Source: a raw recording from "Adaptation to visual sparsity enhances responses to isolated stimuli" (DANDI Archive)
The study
The authors image genetically targeted neurons of the motion-vision pathways in the optic lobe of living, head-fixed flies viewing light and dark patterns. They ask how these neurons adapt to stimulus sparsity, that is, whether contrast changes are rare and isolated or dense.

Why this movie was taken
It is one of many recordings across cell types of the ON (brightening) and OFF (darkening) pathways; nobody chose it for what it shows. It films Mi1 neurons (ON-pathway medulla cells) expressing GCaMP6f (R19F01 driver; brighter = more calcium) in a female, 2-7 days old, in one optical plane. Top: fluorescence. Bottom: difference from each pixel's median in the clip (grey none, white brighter, black dimmer). It covers the first minute of a 15 min recording: 195 frames, each averaging 4 raw frames, about 0.31 s apart at the stated 13 frames/s (the file also carries a conflicting rate of 3). Background was subtracted and the images smoothed; large alignment jumps were undone in 149 raw frames, and any remaining whole-image jumps are not neural activity. Speckle is photon noise; paired black and white edges may be tissue motion, faint stripes stray stimulus light. Stimulus identity and times, and the scale, are not recorded; orientation may be rotated or mirrored.

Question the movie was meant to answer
Does calcium in Mi1 neurons change during visual stimulation, and if so when, where and in which direction?

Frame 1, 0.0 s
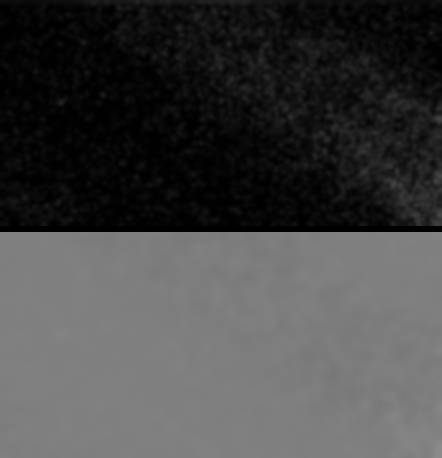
Mi1 neurons are columnar cells of the fly's medulla, one for each point in visual space, and here they sit at low calcium, slightly below their median for this minute. A faint arc of GCaMP6f fluorescence, strongest toward one end, is probably a layer of Mi1 arbors from many neighbouring columns cut by the optical plane. Its medulla layer cannot be identified, and photon noise hides single columns. The difference image is almost uniformly grey and marginally negative along the whole arc, so no part of it shows a calcium excess. The uneven baseline along the arc could reflect expression or tilt of the plane as much as calcium.

From other work, photoreceptors drive the lamina neuron L1, whose glutamate inhibits Mi1 through the chloride channel GluClα, and GABA acting on Rdl receptors adds to ON responses (PMC6845231). Brightening reduces L1's release, so Mi1 depolarizes, calcium enters, and its cholinergic terminals excite T4, the first direction-selective ON cells. Mi1 signals mainly with graded voltage, and GCaMP6f reports the slower calcium that follows.

The experiment asks how such responses adapt when contrast changes are sparse or dense. Light-driven activity should appear as brief, local or layer-wide calcium rises, but without stimulus times this frame cannot be called a pre-stimulus baseline.

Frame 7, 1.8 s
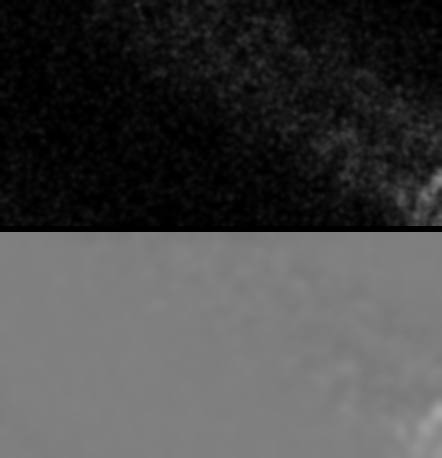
Mi1 neurons along the arc go through a small calcium transient. GCaMP6f fluorescence is already up at 0.3 s, strongest overall at about 0.6 s, and has lost most of its excess by 1.5-1.8 s. The rise takes two or three frames and the fall about a second. The arbors at the brighter end rise most, peak at 0.6-0.9 s, and are still raised at 1.8 s.

Because the rise is nearly simultaneous across many columns and the difference is almost purely positive, a shared depolarization is likelier than sideways tissue movement, though a shift in depth could contribute. Brightening over much of the visual field could produce this by relieving L1's inhibition of Mi1. However, the tissue-free background gets no grainier, as stray stimulus light would make it, and the transient starts with the recording. L3 and T4/T5 recordings from other flies also change in their first second, so the onset of laser scanning may be the trigger. The slow fall probably mixes calcium clearance, indicator unbinding and any lasting input.

The uneven patches keep roughly the same arrangement as they brighten and fade, so they are probably fixed groups of arbors. The stronger end could reflect expression, focus or input. One transient cannot show adaptation.

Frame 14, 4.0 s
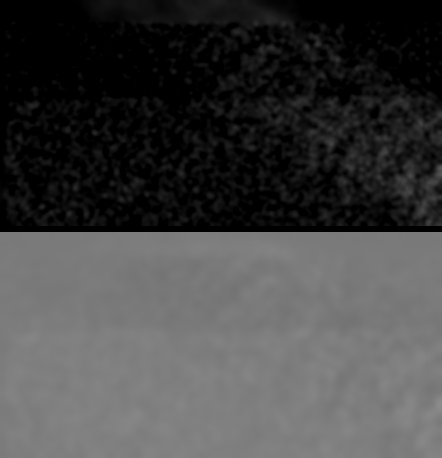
The Mi1 neurons finish their calcium transient and then stay quiet. The arbors at the brighter end, the last to recover, lose most of their remaining excess GCaMP6f signal by 2.2 s and are close to their median by 2.5 s. From then until 3.7 s the arc stays at or marginally below its median, with only small flickers. The whole decline from the peak thus takes roughly two seconds at this end, longer than elsewhere. Calcium clearance and indicator unbinding probably set much of it, with a larger peak or longer-lasting input prolonging it there.

The quiet period means no new calcium rise large enough to detect, but small voltage changes could pass unseen. The tissue-free background is at its quietest here, which fits a dark or dim display; darkness should keep L1's inhibition of Mi1 high. The slight dimming is too weak to show that.

At 4.0 s the Mi1 columns have not yet responded, but light has probably reached the fly: below a sharp horizontal border the tissue-free background brightens and its photon noise more than doubles, as expected when stimulus light switches on partway through a scan. The strip at the top edge is only a filled border.

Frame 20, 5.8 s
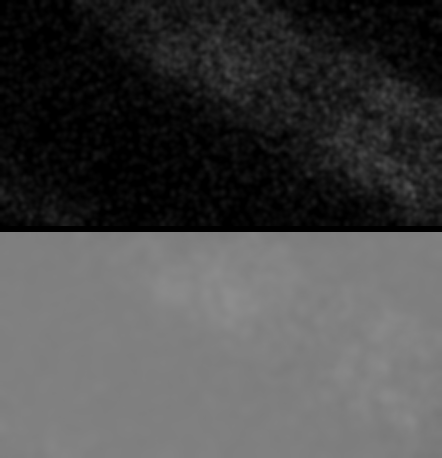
Mi1 neurons along the whole arc go through a strong calcium transient just after light comes on. GCaMP6f rises abruptly between 4.0 and 4.3 s, peaks at 4.6-4.9 s, falls to roughly half by 5.2 s and is only slightly above median at 5.8 s. The brighter end rises about seven times further than in the small transient at 0.6 s, so the two need not share a cause.

The photon noise in tissue-free background, raised at 4.0 s, stays about threefold higher through 4.9 s and is falling at 5.2 s. Stimulus light therefore probably lasted about 1 s. Calcium climbs within a frame of its onset and declines as it ends, at nearly the same time in all columns. This is what a full-field or wide ON stimulus should do by relieving inhibition of Mi1.

Several bright patches keep their places from 4.6 to 5.5 s while dimming together. They are therefore probably arbors of single columns or small groups. A faint patch away from the arc rises and falls too, perhaps another Mi1 arbor layer. The brighter end rises most, yet the middle of the arc keeps at least as much excess at 5.8 s, so slower recovery at that end is not a fixed property.

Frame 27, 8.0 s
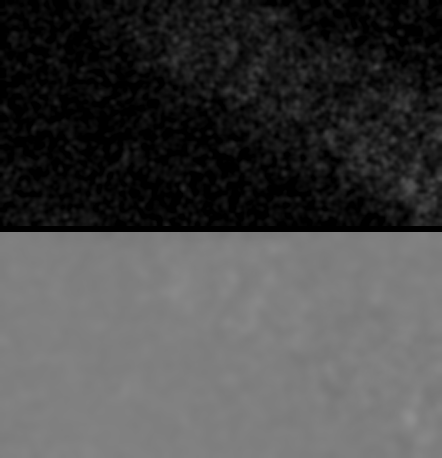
Mi1 neurons along the arc give another shared calcium transient as the last of the previous signal clears. GCaMP6f has nearly doubled again at 6.2 s, is strong by 6.5 s, highest at 6.8 s in the arbors of the brighter end, well below peak by 7.4 s, and near median at 8.0 s. This response comes about 2 s after the last, with similar size, so Mi1 can respond again after 2 s. Two comparable events do not measure adaptation.

The light cue repeats as well. Tissue-free background brightens below a horizontal border at 6.2 s, and its photon noise stays high until about 7.1 s. Both strong responses thus start with stray light that lasts about 1 s and end after it goes, which is good evidence that brightening drives them. No such light appeared near 2 s, so no response was missing there. At 8.0 s the background noise is starting to rise again, before the arc responds.

One compact spot at the brighter end stays in place from 6.5 to 8.0 s and fades last, probably a single column's arbor with stronger or longer calcium entry.

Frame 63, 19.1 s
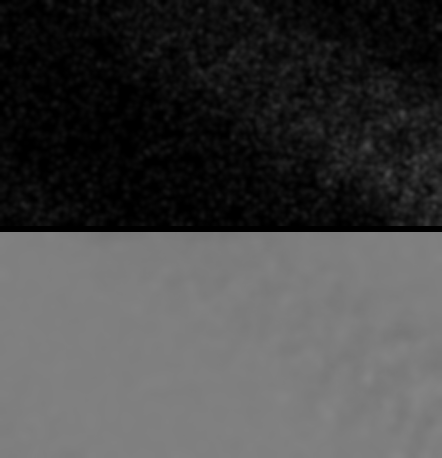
Mi1 neurons respond five more times, once every 2 s or so, and clear most of their calcium between responses. GCaMP6f peaks near 8.6, 10.8, 12.6, 14.8 and 16.7 s along the whole arc at once, each rise lasting about 1 s at half height. Each follows stray light: tissue-free background brightens, often with a horizontal border, at about 8.0, 10.2, 12.0, 14.2 and 16.3 s, and its photon noise stays high for about 1 s. Mi1 therefore probably follows a wide light cycling about 1 s on and 1 s off. In L3 neurons of another fly, calcium falls during the same kind of light pulses and rebounds afterwards, so the light itself is not being mistaken for calcium.

After 17.2 s the light does not return, and the arc settles by 18.5 s and is still quiet at 19.1 s, as expected if it follows the stimulus rather than its own rhythm.

The compact spot and several neighbouring patches return in nearly the same places, supporting fixed arbors of single columns or small groups with repeatably stronger signal. An elongated process beside the spot, probably a Mi1 neurite, brightens with them. Response peaks do not decline steadily: they grow somewhat at the brighter end and hardly change toward the dim end, so no strong adaptation shows at this spacing.

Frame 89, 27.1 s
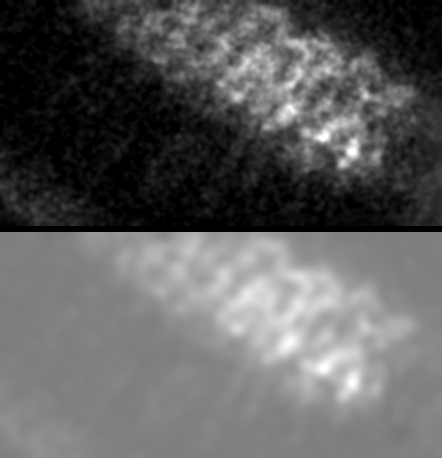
Mi1 neurons pass from a quiet stretch of about 5 s into a strong, wide calcium rise. GCaMP6f stays near rest across most of the arc from 19.1 to 24.3 s with no transient, because the light pulses that drove the 2 s responses have stopped. Strips at the top edge at 20.3 and 21.8 s are filled borders and say nothing about the stimulus.

Arbors at the brighter extremity rise alone at about 20.9-23.1 s, a local response or tissue edging into view. From 24.6 s calcium climbs more widely. Two groups of patches near the brighter end stand out at 25.2-25.8 s, then level off, while the middle and dim end keep climbing to a high level at 27.1 s. The patch away from the arc also rises, dips and rises again, so two overlapping inputs are possible. Unlike the earlier shared responses, columns here do not rise together, so drive may differ across visual space.

Tissue motion complicates the end of this rise. The arc jumps sideways at 26.8 s, and the farthest columns leave the imaged field at 26.8-27.1 s, so their activity is unknown there. This rise brings no stray light like that of the earlier pulses; its stimulus, if any, is dimmer, smaller or differently placed.

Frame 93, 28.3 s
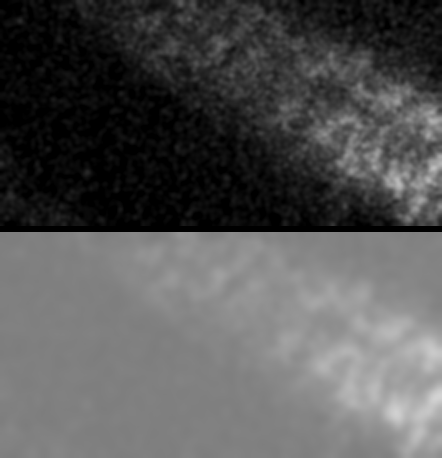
Mi1 neurons near the arc's brighter end reach their peak late, while the rest of the arc is already recovering. Columns in the middle and dim end are highest at 27.1-27.4 s, whereas the patches near the brighter end are only about half risen at 27.1 s and peak at 27.7 s. GCaMP6f then falls everywhere, and by 28.3 s most remaining excess is near the brighter end. The off-arc patch peaks at 27.4 s and fades too, which supports calcium changing in two arbor layers.

The farthest columns appear to switch on abruptly at 27.4 s, but they were outside the imaged field just before, so their onset was not seen. Among columns that stayed in view the lag remains after sideways motion is allowed for. Drive may thus reach neighbouring parts of visual space at different times, as a moving edge would. However, the plane also seems to change depth at 27.4 s, when the patch pattern of the earlier light-driven responses returns with the compact spot and its neurite, so the lag is not secure.

The compact spot loses brightness in step with its neighbours, roughly halving from 28.0 to 28.3 s. Calcium clearance and indicator unbinding are enough to explain that.

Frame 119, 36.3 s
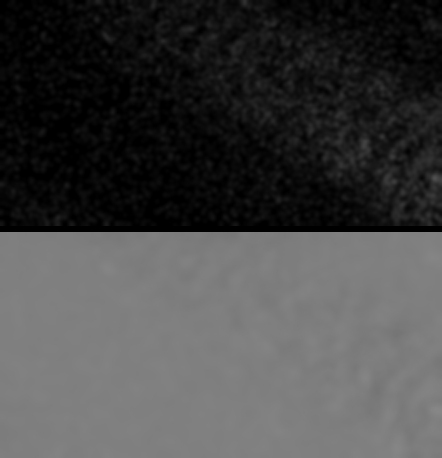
Mi1 neurons clear the large response by 29.5 s and then show no further calcium rise through 36.3 s. GCaMP6f falls to about its resting level along the whole arc within 1.2 s, and the faint arc stays visible. Excess signal roughly halves every 0.3 s, much as it did after the light-driven responses near 5-17 s, so calcium clearance and indicator unbinding are enough to explain the loss without the layer leaving the plane.

The following quiet resembles 19.1-24.3 s. No transient interrupts it, so nothing here drives the columns as the 2 s light pulses did. A sparse or irregular stimulus would produce such gaps; steady light or darkness would also fit. Faint bands at the field's top edge at 32.3 and 33.5 s are filled borders, not stimulus light.

Slight texture at the brighter end at 35.1-36.3 s has paired light and dark edges, so probably reflects small tissue motion. With resting fluorescence so low, extra inhibition by L1 would be hard to see.

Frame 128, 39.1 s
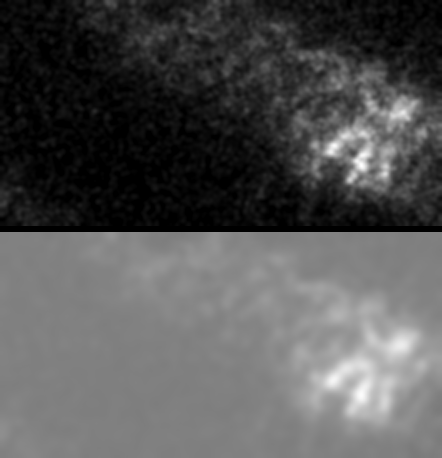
Mi1 neurons end about 8 s of quiet with a strong calcium rise that is first obvious in a few columns and soon involves most of the arc. GCaMP6f stays near rest through 37.2 s, apart from a one-frame flicker at the brighter extremity at 36.6 s, and starts to climb at 37.5-37.8 s. By 38.2 s two groups of arbors near the brighter end stand out. By 38.8 s the arbors between and around them have joined, and by 39.1 s signal reaches the dim end and, faintly, the off-arc patch.

The two groups keep their places and the change is almost purely positive, so calcium entry explains this better than sideways motion, though a depth shift could add to it. By 38.2 s mid-arc columns have already covered half or more of their rise to 39.1 s, as the two groups have, so those groups stand out mainly because their signal is stronger. The columns nearest the dim end do lag. This is not the same order as at 27 s, when patches near the brighter end peaked last.

Calcium is still high about 0.9 s after the rise is obvious, suggesting lasting or repeated drive. No stray light like that of the 2 s pulses accompanies it, so the stimulus is unidentified. Strong responding after quiet fits recovery from adaptation, but unknown stimulus strength leaves that untested.

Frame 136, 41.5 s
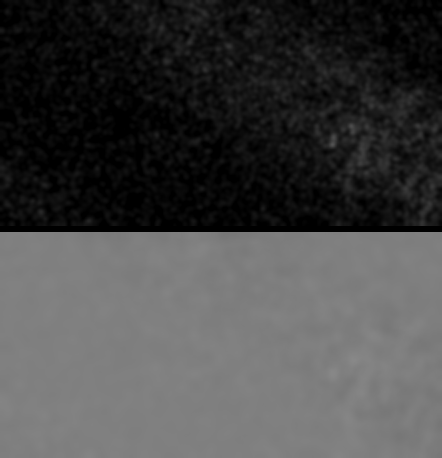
Mi1 neurons hold high calcium for longer than in the earlier isolated transients, then return to rest, and different parts of the arc fall on different schedules. GCaMP6f at the brighter end stays near its peak through 39.4 s and has clearly dropped by 40.0 s, while arbors toward the dim end remain as raised as before, or slightly more so, until about 40.3 s. Because the dim end does not decay in parallel, those columns probably receive later or longer ON drive, perhaps a second brightening in their part of visual space, which supports the lasting or repeated drive I suggested at 39.1 s.

By 40.6 s the residual calcium is confined mainly to a horseshoe of fixed patches, a thin neurite beside them and the dim-end arbors. Nearly all of it is gone by 41.2 s, and the arc is at its median by 41.5 s. Clearance after the drive ended explains most of this, but the patches blur at 40.0 s and shift by 41.2-41.5 s, so tissue motion may have hastened the final loss.

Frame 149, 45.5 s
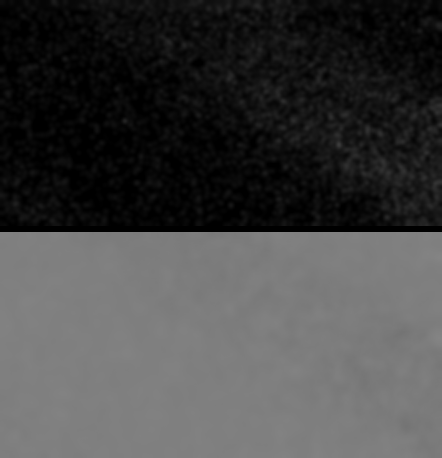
Mi1 neurons stay at rest for these 4 s. The last trace of the horseshoe of patches, still faintly visible at 41.5 s, is gone by 42.2 s, and after that GCaMP6f holds at or just below its median along the whole arc, with no transient. The arc itself remains visible, so the arbors have not simply left the plane.

The slight dimming at the brighter end from about 44.3 s only returns the arbors to the level seen in other quiet stretches. The median is raised by the many active frames, so this is no sign of extra L1 inhibition or of bleaching.

A band at the field's top edge at 43.7 s is a filled border and carries no stimulus information. This third long quiet stretch fits rare ON drive in this part of the minute, although steady light or darkness would look the same.

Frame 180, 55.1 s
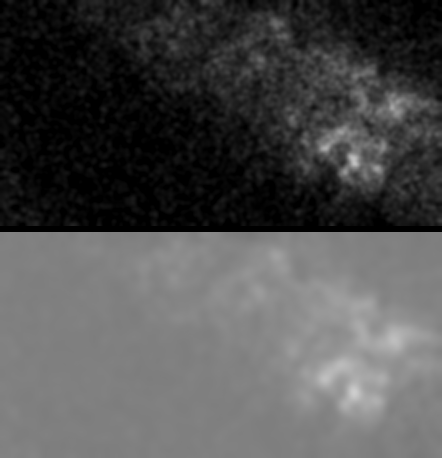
Mi1 neurons respond across the arc twice more in this interval, resting in between. The first rise starts at about 46.2 s and by 47.1 s GCaMP6f is very high from the brighter end to the dim end. The dim end peaks at 46.8 s and is already falling at 47.1 s, whereas the brighter end stays near its peak until 47.4 s. At 48.6 s most of the arc is near its median, and the remaining excess sits at the brighter end. Later or longer drive there explains this better than slow clearance alone, because the peak itself comes later. The arc stays at rest from about 49.5 s, with no brief response, until it becomes active again at 54.5-55.1 s, more weakly toward the dim end.

The same horseshoe of patches and its compact spots return at 55.1 s, slightly displaced together. This suggests small tissue motion over a fixed set of strongly signalling arbors.

The second signal is still rising at 55.1 s, so its smaller size is not evidence of adaptation. The responses near 39, 47 and 55 s come about every 8 s, far apart compared with the 2 s pulses before 17 s, and none brings their stray light. Three events hint at a slower rhythm but do not establish one.

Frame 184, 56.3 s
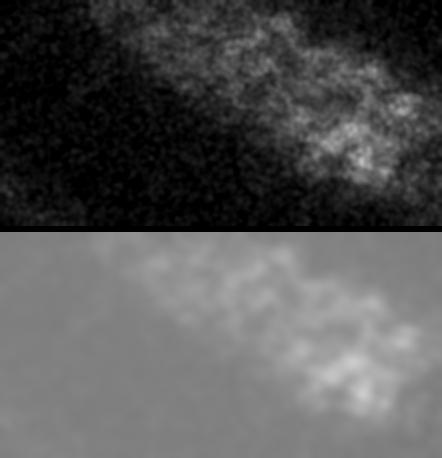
Mi1 neurons complete the rise that was only beginning at 55.1 s, so the weak response I described then was an early phase, not a small one. Arbors at the brighter end reach very high calcium by 55.4 s, peak at 55.7 s, ease at 56.0 s and have fallen to about their 55.1 s level by 56.3 s. Columns toward the dim end climb slightly more slowly, are highest at 55.7-56.0 s and remain above their 55.1 s level at 56.3 s, so the excess is now more even along the arc.

The same lag appeared around 40 s, which makes later or longer drive in the dim-end columns more plausible, though slower calcium clearance there would look similar. The faint off-arc patch rises as well, supporting calcium entry in two arbor layers.

The horseshoe and its compact spots stay recognisable but blur and shift slightly by 56.3 s. The brighter end nevertheless falls no faster than after the light-driven responses near 5-17 s, so calcium clearance and indicator unbinding can account for the drop without depth motion.

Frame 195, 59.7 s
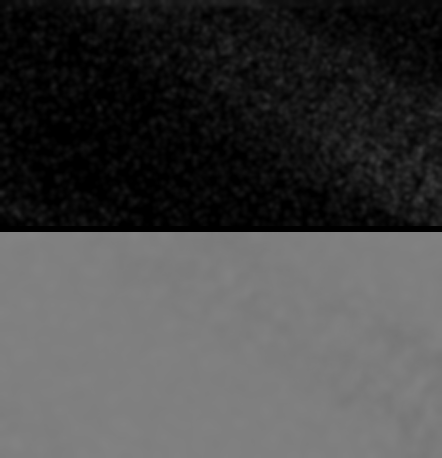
Mi1 neurons clear the last response of the minute and return to rest, the brighter end first. Arbors there lose most of their excess GCaMP6f by 56.9 s and are about at median by 57.5 s, while columns from mid-arc toward the dim end still hold calcium. One compact mid-arc patch stays in place and is just detectable at 57.8 s. By 58.5 s the whole arc is quiet, and it remains so at 59.7 s.

At 48.6 s the brighter end was last to recover, and during the 2 s pulses both ends rose and fell almost together. Permanently slower clearance toward the dim end is therefore unlikely to explain this lag. Later or longer drive to those columns fits better, although tissue motion still blurs the comparison.

Over the minute, Mi1 calcium changes as transient rises separated by rest. Seven regular responses follow stray-light pulses, so ON drive is well supported there. The later, rarer and often longer responses lack that cue, and their cause is unknown. Slight dimming at the brighter end is no secure evidence of inhibition, and adaptation is not tested.

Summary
Mi1 neurons relay brightening from L1 to T4. From other work, light lowers L1's glutamate release and so relieves inhibition of Mi1 through GluClα, while GABA receptors (Rdl) also shape the response (PMC6845231). Here GCaMP6f shows low calcium broken by shared rises along the arc of arbors, probably many neighbouring columns. A small transient peaks near 0.6 s, just after recording starts, without stray light. Seven strong responses then peak about every 2 s from 4.6 to 17 s. Each begins within about a frame of stray light that lasts about 1 s, and rises almost together along the arc. After several quiet seconds a different pattern follows: an uneven rise from 24.6 s that peaks at 27.1-27.7 s, then responses near 39, 47 and 55.7 s. At the brighter end those near 39 and 47 s last about 2 s at half height, against about 1 s for the seven. Calcium returns to rest after each, at rates that clearance and indicator unbinding can explain. Tissue motion mainly disturbs the 26.8-28.3 s frames.

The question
Yes for the early part. Calcium rises during seven light pulses, across the whole arc, most at one end, and falls as each ends. The pulse times come from extra photon noise and horizontal borders in tissue-free background, starting at about 4.0, 6.2, 8.0, 10.2, 12.0, 14.2 and 16.3 s. In another fly, L3 calcium falls during similar pulses, so the Mi1 rise is not the stray light itself. The direction matches ON drive. The later rises, in the 27.1-28.3, 38.2-40.6, 47.1 and 55.1-56.3 s frames, are real calcium changes but bring no comparable stray light, so I cannot link them to a stimulus. The 0.0, 45.5 and 59.7 s frames show rest. Slight dimming is too weak to show inhibition, and adaptation is untested.

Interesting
1. Peaks through the seven pulses show no common decline: from first to last they grow about 8% at the brighter end and shrink about 23% toward the middle and dim end. Mi1 may largely recover within each cycle, or adaptation may finish early. Confidence is low, because small tissue shifts and coarse sampling affect peaks. Repeating identical flashes at several intervals, with a motion-reference label, would test this.

2. The responses near 39 and 47 s outlast those in the train. They could reflect longer ON drive, slower clearance after larger calcium entry, or altered gain after quiet. The brighter end's later peak levels are similar to those in the train, which argues against larger entry there. The difference is clear; its cause is not. Aligning stimulus times, then giving equal flashes after short and long gaps, would separate these.

3. Columns toward the dim end recover 0.6-0.9 s later than the brighter end near 40 and 57 s, the order reverses near 48 s, and in the train all columns rise within about 0.1 s of each other. The later drive may thus reach parts of visual space at different times, as a moving edge or patterned stimulus would. I am moderately sure of the lag and unsure of its origin. Mapping each column's receptive field and comparing full-field flashes with moving edges, using volumetric imaging, would test it.

